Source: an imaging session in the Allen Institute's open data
# A visual cortex neuron that fires on volleys the screen does not time

For an hour, a neuron in a mouse's primary visual cortex was watched from both sides: the glutamate arriving at dozens of its synapses, and the calcium that marks its own firing. One might expect the pictures on the screen to set the timing of both. Mostly they did not. The cell tended to fire at the crest of brief volleys of input that swept its deep and superficial dendrites together, and these volleys fell at different moments each time the same movie was shown. When the mouse ran, that synchrony all but disappeared, while the visual signals carried by individual synapses remained.

This is one cell in one mouse. It shows at the level of single synapses something usually inferred from voltage recordings: in a resting animal, the surrounding network has a large say in when a sensory neuron fires.

## The cell and the experiment

A pyramidal neuron in the upper cortex collects excitation on two arbors. Its basal dendrites spread around the cell body and are known to receive mainly local input and input ascending from layer 4. Its apical tuft spreads through layer 1, among axons from other cortical areas and the thalamus. A common view is that the basal arbor reports what the eye sees and the tuft supplies context.

The cell studied here lay 165 µm deep in a 16-week-old male mouse. Its depth and spiny dendrites suggest a layer 2/3 pyramidal neuron. It carried a fast glutamate sensor, iGluSnFR4f, and a red calcium sensor, RCaMP3. A two-photon microscope sampled two planes at once, more than 120 times a second. One held the cell body and six patches of dendrite, taken here to be basal. The other held five patches of tuft, 14 µm below the surface.

Glutamate was followed at 137 sites. At 59 of them, 27 basal and 32 in the tuft, it came in clusters over time, unlike detector noise. These are the "inputs" below, each probably one synapse. The other sites were mostly too faint to judge singly. The sample is a tiny part of the cell's thousands of synapses, and it includes no inhibition.

The head-fixed mouse had no task and was free to run on a wheel, which it did for 10% of the 65 minutes. It saw drifting gratings in eight directions, 20 times each, separated by one to a few seconds of grey. It also saw five showings each of three natural film clips, shuffled versions of them, and "zebra noise", a five-minute movie of shifting stripes. Inputs responded 80 to 95 ms after a grating appeared, and zebra-noise responses lined up across the hour, so the stimulus and imaging clocks agreed.

## The cell fires at the crest of a brief volley

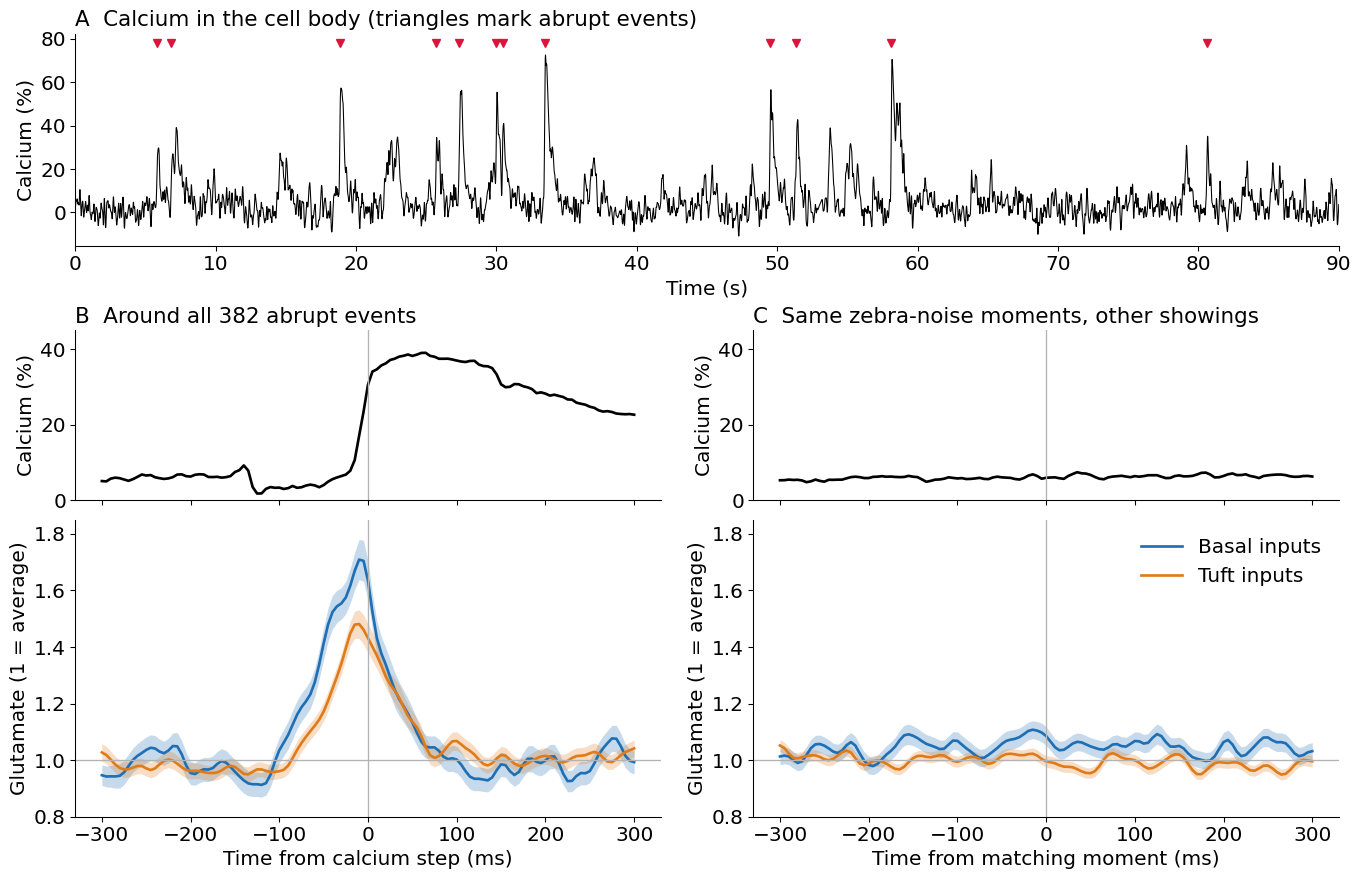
The cell body produced 382 abrupt calcium events, about six a minute, with a median gap of 5.2 s (panel A). The average event raised fluorescence by 36% and fell halfway back about a quarter of a second after its peak (its small notches in panel B come from how events were picked). These are presumably spikes or short bursts, and "firing" below refers to them.

In the 80 ms leading up to an event, glutamate averaged 47% above its usual level on the basal dendrites and 28% on the tuft (panel B). The volley was 60 to 70 ms wide at half height and peaked just as calcium began to climb. There was no slow build-up in the preceding half second, and input was back to normal 100 ms afterwards. Since glutamate rose first and fell while calcium was still high, it cannot be the calcium signal leaking into the other colour. Another 416 smaller or slower calcium transients were preceded by weaker volleys, of 35% and 18%.

Participation was broad. Of the 59 inputs, 46 rose significantly before firing, including 26 of the 32 in the tuft. Even the faint sites rose, by 31% on the basal dendrites and 12% on the tuft, so some of the rise may be glutamate spilling over from other cells' synapses. The basal surge was centred about 10 ms earlier than the tuft's, although scanning order could account for much of that.

This small sample said a good deal about the output. For events not used in fitting, the inputs distinguished a moment before firing from a nearby ordinary moment 78% of the time, against 50% by chance. Basal inputs alone scored 74% and tuft inputs alone 69%. A volley was still no guarantee. Of the hundred largest, 30 came with an abrupt event, where chance would give one. Conversely, in these noisy signals a volley stood clear of ordinary fluctuations before only about three events in ten.

The probable mechanism is simple summation. Many presynaptic cells become active within a few tens of milliseconds, and their combined effect carries the membrane over threshold. A few dozen synapses can predict the result because they act as a poll of the thousands unseen. The tuft's participation does not show that the tuft causes firing, since it could merely be hearing the same network event.

## The screen does not time the volleys

Zebra noise filled 25 minutes, and 181 of the cell's events fell within it. If particular frames had triggered them, the same frames should have done so again. Yet at the matching moments of the other four showings, an event recurred within 100 ms only about 3% of the time, close to the chance rate of 2.4%. Basal glutamate at those moments rose by 4%, against about 40% when the cell actually fired, and tuft glutamate did not rise at all (panel C above).

The two arbors told the same story without reference to the cell body. In the resting mouse, their pooled inputs fluctuated together with a correlation of 0.12, measured in 50 ms steps. That is small, as expected of signals dominated by photon noise, but far beyond chance. During movies, basal input from one showing and tuft input from another correlated at only 0.003. Synchrony was just as strong in the brief grey intervals, at 0.13, and it persisted at 0.09 away from the cell's own events. The screen may still affect its strength, which was 0.18 during shuffled film and 0.09 during zebra noise or natural film.

Tissue movement is an unlikely source. Synchrony was strong when the wheel was perfectly still, and it was unchanged after allowing for flicker in the cell body's green fluorescence, a rough gauge of motion. The volleys therefore seem to arise within the brain, though whether in local cortex, the thalamus or farther away cannot be told. Eye movements were not available and could account for some volleys, since saccades are known to drive mouse visual cortex even on a grey screen (Miura and Scanziani, Nature, 2022).

## The synchrony dissolves during running

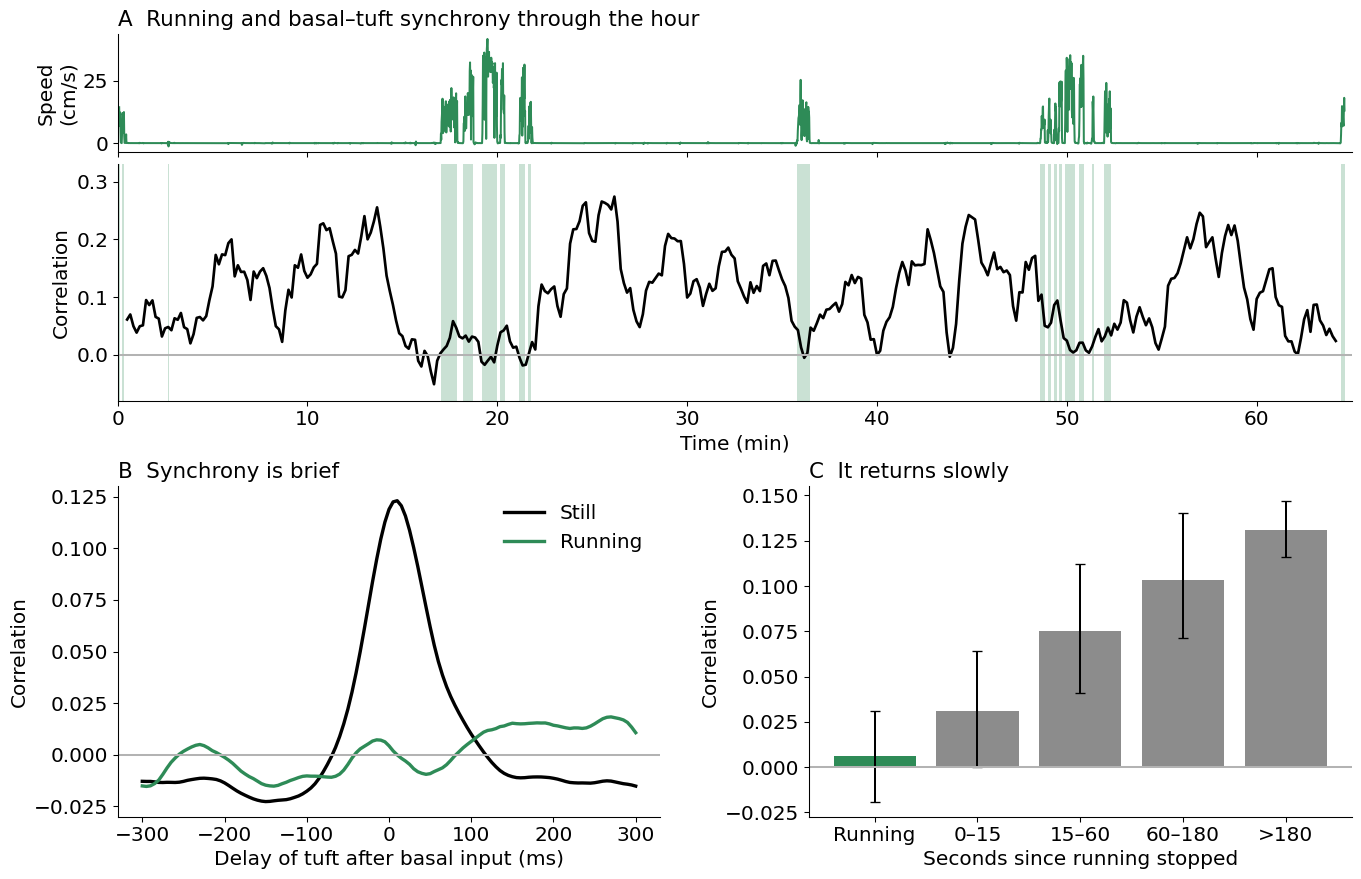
At rest, the two arbors were coupled over a span of about 50 ms. During running, their correlation fell from 0.12 to 0.006, indistinguishable from zero (panels A and B; the curves in B are smoothed). With the faint sites included, it fell from 0.10 to 0.03. It was near zero in each of the three main running episodes, and lower than at rest for every kind of stimulus. Within each arbor, coupling between separate branches fell by a little over half.

Synchrony returned slowly (panel C, with 95% intervals). It was 0.03 in the first 15 s after the mouse stopped, 0.08 over the rest of the first minute, 0.10 over the next two minutes, and 0.13 thereafter. Before the first long run it had already vanished for two minutes, and it sometimes dipped with no running at all. This looks more like a state of arousal than a direct effect of moving the legs.

Running did not simply spoil the recording. The pooled signals became less variable, which argues against added movement noise. The visually reliable inputs also followed zebra noise equally well whether the mouse ran or paused: within one showing, their match to the other showings was 0.10 during running and 0.11 during pauses.

The cell's output changed too. Outside zebra noise, it fired 5.6 times a minute at rest and 0.9 times a minute during running. During zebra noise it kept firing, 7.1 times a minute at rest and 8.5 while running. That last figure rests on 17 events in two minutes, mostly from one early episode. Zebra noise may supply drive that stands in for the volleys, but these events were no more closely tied to the movie than those at rest.

Average input did not fall to explain the silence. About 15 inputs rose during running, by up to 70%, and about nine fell, by up to 30%. Those changes are uncertain, however, because they tracked each site's baseline brightness, as they would if the focus had shifted.

Intracellular recordings have long shown that large voltage fluctuations in quiet wakefulness give way to a steadier membrane potential during locomotion. Cholinergic axons in visual cortex are known to stay active throughout walking and to quieten slowly afterwards (Reimer and colleagues, Nature Communications, 2016). Acetylcholine is thus a reasonable guess for what suppresses the volleys, though neither it nor pupil size was measured here.

## Vision reaches about half the inputs on both arbors

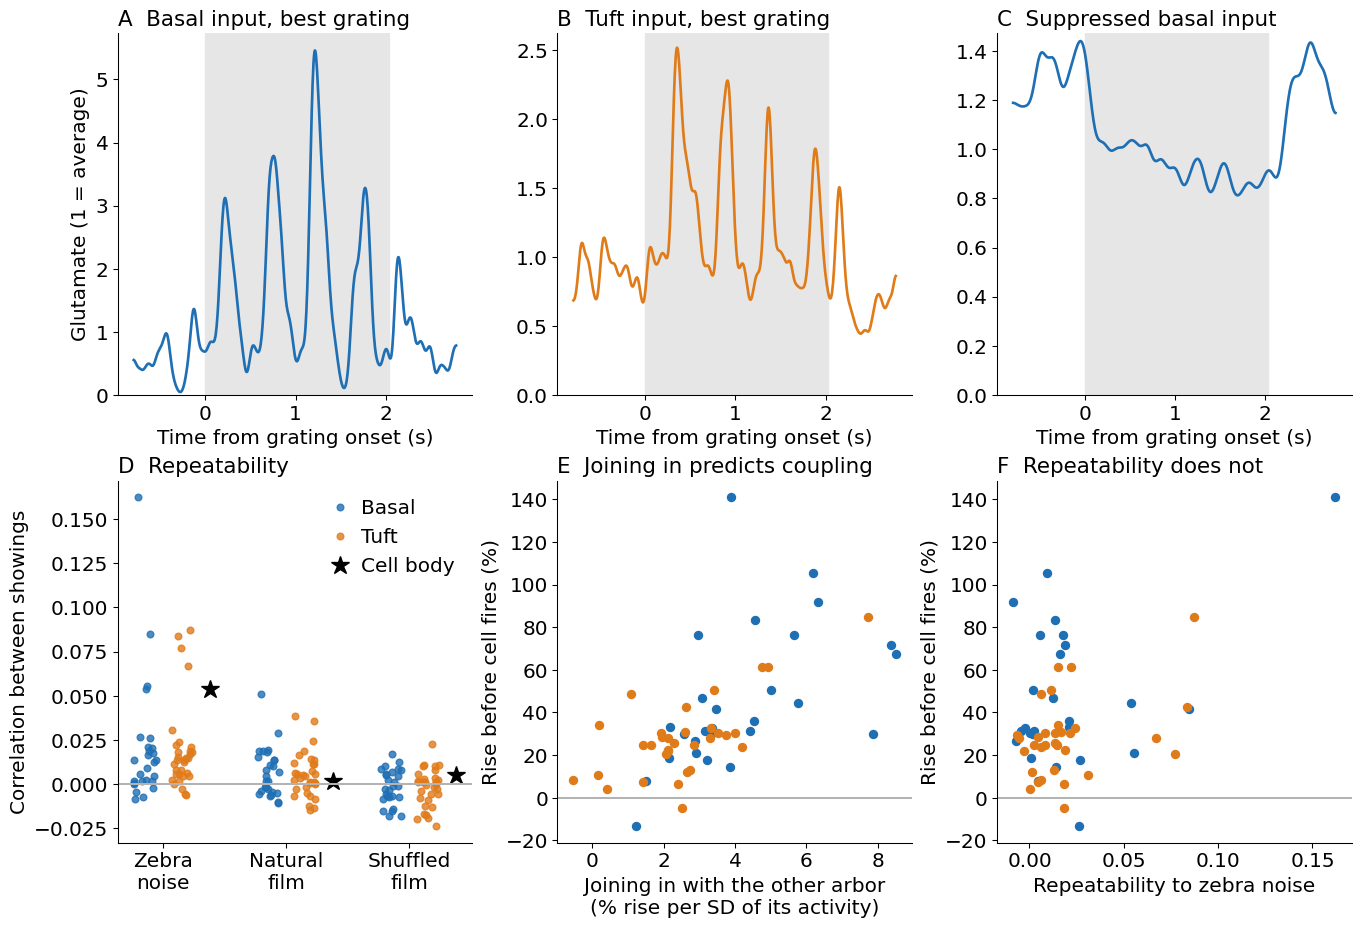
Some test revealed a visual signal in 17 of 32 tuft inputs and 16 of 27 basal inputs, although the tuft's sites were over twice as bright and so easier to test. Gratings excited ten tuft and seven basal inputs, but raised the average signal on either arbor by only 9 to 10%.

Eleven inputs, five of them in the tuft, pulsed in step with the bars, which passed twice a second (panels A and B). Such locking is the signature of presynaptic cells that care where light and dark fall, such as cortical simple cells or thalamic relay cells. Even the top of layer 1 therefore receives information about the position of a pattern, and not only diffuse context.

Only four inputs, two on each arbor, clearly preferred some directions to others. The cell body itself responded only weakly to gratings, brightening by about 2% in the first second.

Two basal inputs, 3 µm apart, were suppressed by gratings. One dropped by 30% and stayed down until the grating ended (panel C). The other dropped by 19%, almost entirely in the second half of the session. Their parent neurons are probably inhibited by large, high-contrast patterns.

The movies differed sharply (panel D). Zebra noise drew repeatable responses from 18 inputs, nine on each arbor. Natural film did so from four, and shuffled film from none. The average correlation between showings was 0.020 for zebra noise and 0.006 for natural film, and the gap remained when duration was matched. Eight inputs accounted for 58% of the summed repeatability to zebra noise. Inputs that were reliable early in the hour tended to be reliable late, with a rank correlation of about 0.3. The dense, high-contrast edges of zebra noise probably suit the presynaptic cells better than the film does.

The eight most reliable inputs mostly reported different things: the median similarity between their responses was 0.03, on a scale where 1 is identical. The cell body did carry a small repeatable response to zebra noise, with a correlation of 0.05 between showings, and none to the films. That response resembled six of the 18 reliable inputs, five of them basal, and ran opposite to one tuft input. So vision does bias the output, and the bias seems to follow the basal arbor. In other work, layer 2/3 neurons kept their orientation tuning when the tuft was cut off, though even losing two basal dendrites shifted it only slightly (Park and colleagues, Nature Communications, 2019).

## Inputs that join the crowd best anticipate firing

Inputs differed widely in how much they rose before the cell fired. The median was 30%, and the range ran from a 13% fall to a 141% rise. These differences were moderately stable, with a rank correlation of 0.44 between the earlier and later halves of the events.

What best predicted an input's rise was how readily it joined in with activity on the other arbor, judged only at times when the cell was not firing. The rank correlation was 0.66, and the relation held within each arbor (panel E above). The same inputs thus seem to take part in volleys whether or not the cell fires. Visual repeatability predicted little, at 0.14, which chance could produce (panel F). The two inputs suppressed by gratings rose least of all the basal inputs.

One synapse goes against this pattern. The most visually reliable input of all, on a basal dendrite near the cell body, also had the largest rise of the 59, although its tendency to join in was unexceptional. One faint basal site with no repeatable response to zebra noise rose further still, tripling before the cell fired.

Cortical neurons are known to range from "choristers", which fire with the local population, to "soloists", which do not. A similar spectrum may be laid out along this cell's dendrites. Glutamate does not reveal a synapse's strength, and a synapse could predict firing without being strong. Its parent neuron need only sing with the choir.

## Two pairs of tuft synapses act as twins

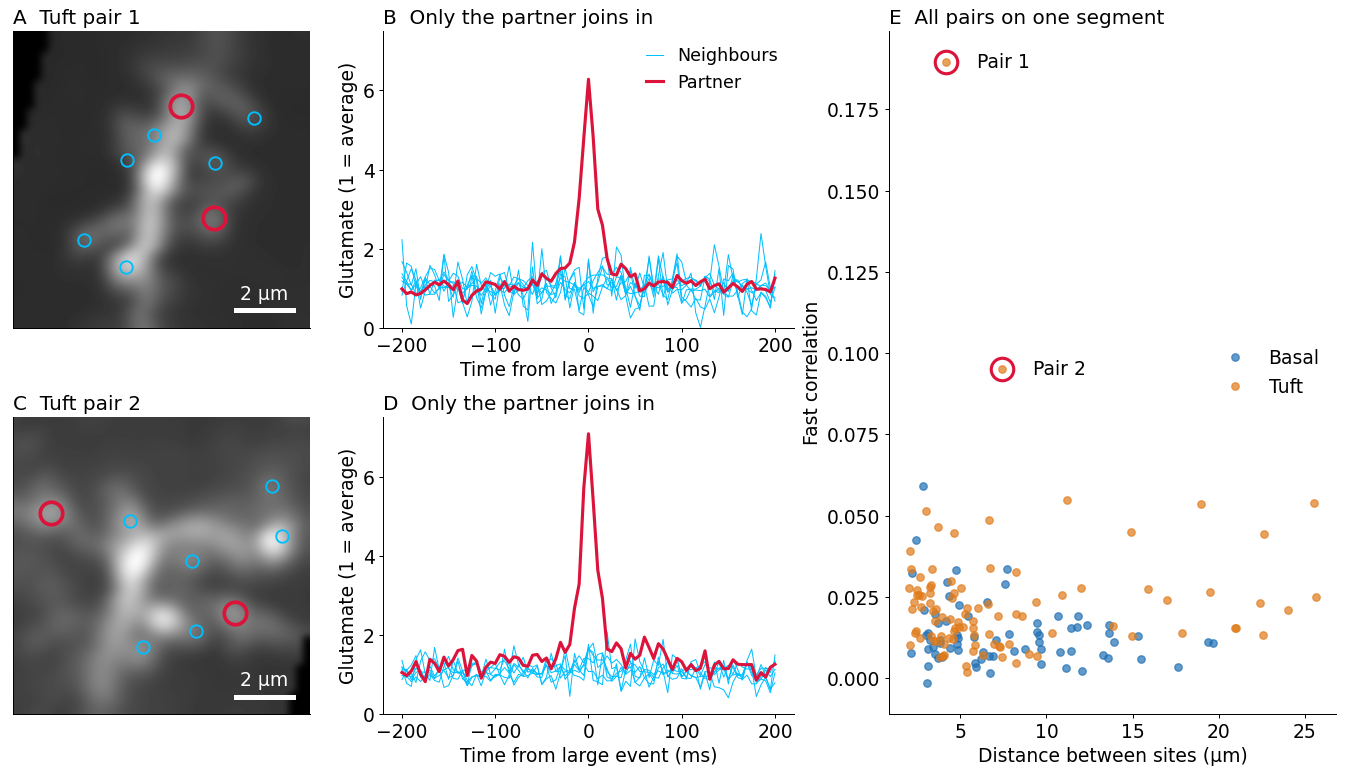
Being neighbours gave most inputs little in common. On the basal arbor, inputs 2 to 10 µm apart correlated at 0.012, and inputs on separate segments at 0.011. In the tuft the values were 0.019 and 0.016.

Two pairs stood out from all 1,699 pairs of inputs more than 2 µm apart. Both were in the tuft, with partners 4.2 and 7.4 µm from each other (red circles, panels A and C). Their correlations were 0.19 and 0.10, whereas the next highest was 0.06 (panel E shows the pairs that share a segment). When one partner had a large glutamate event, the other rose to six or seven times its average, with no measurable delay and in a peak only about 15 ms wide (panels B and D). Other sites on the same segment barely changed, including sites lying between the partners. Spreading glutamate, optical blur or a twitch of the branch should all have involved those neighbours.

Both pairs were coupled in every quarter of the session and on a grey screen. They were also the two pairs whose activity waxed and waned together most over seconds. The first stayed coupled during running, when the general synchrony was gone. The second largely lost its coupling then, perhaps because its source fell quiet.

The simplest explanation is that, in each case, one axon makes two synapses on the same short stretch of dendrite. Such double contacts are known from electron microscopy, though no anatomy confirms these two. The partners did not always act together. A large event at one came with a strong signal at the other 42% and 34% of the time, against 5% by chance. Unreliable transmitter release and missed detections probably both contribute. If the reading is right, two contacts give an axon a second chance to be heard each time it fires.

## How far the picture goes

The glutamate signals were dim, and single release events could not be cleanly separated from noise. Weak visual responses will have been missed, and the percentage changes probably understate the true ones. The 59 inputs were also the clearest sites, so their visual fraction need not hold for the whole cell. The cell's detected events dwindled from about ten a minute in the first quarter hour to about two in the last, as its red fluorescence faded by 27%. Bleaching, drift and a real loss of excitability cannot be told apart, but the volley was as clear before late events as before early ones. A better-matched stimulus might also have driven this cell far more reliably than anything it was shown.

Within those limits, the neuron received two kinds of signal on both arbors. About half of the inputs carried reports about the screen, only a handful of them strongly. Most inputs, including visual ones, also carried a shared pulse that belonged to the resting brain. While the mouse sat still, that pulse was the better guide to when the cell would fire.

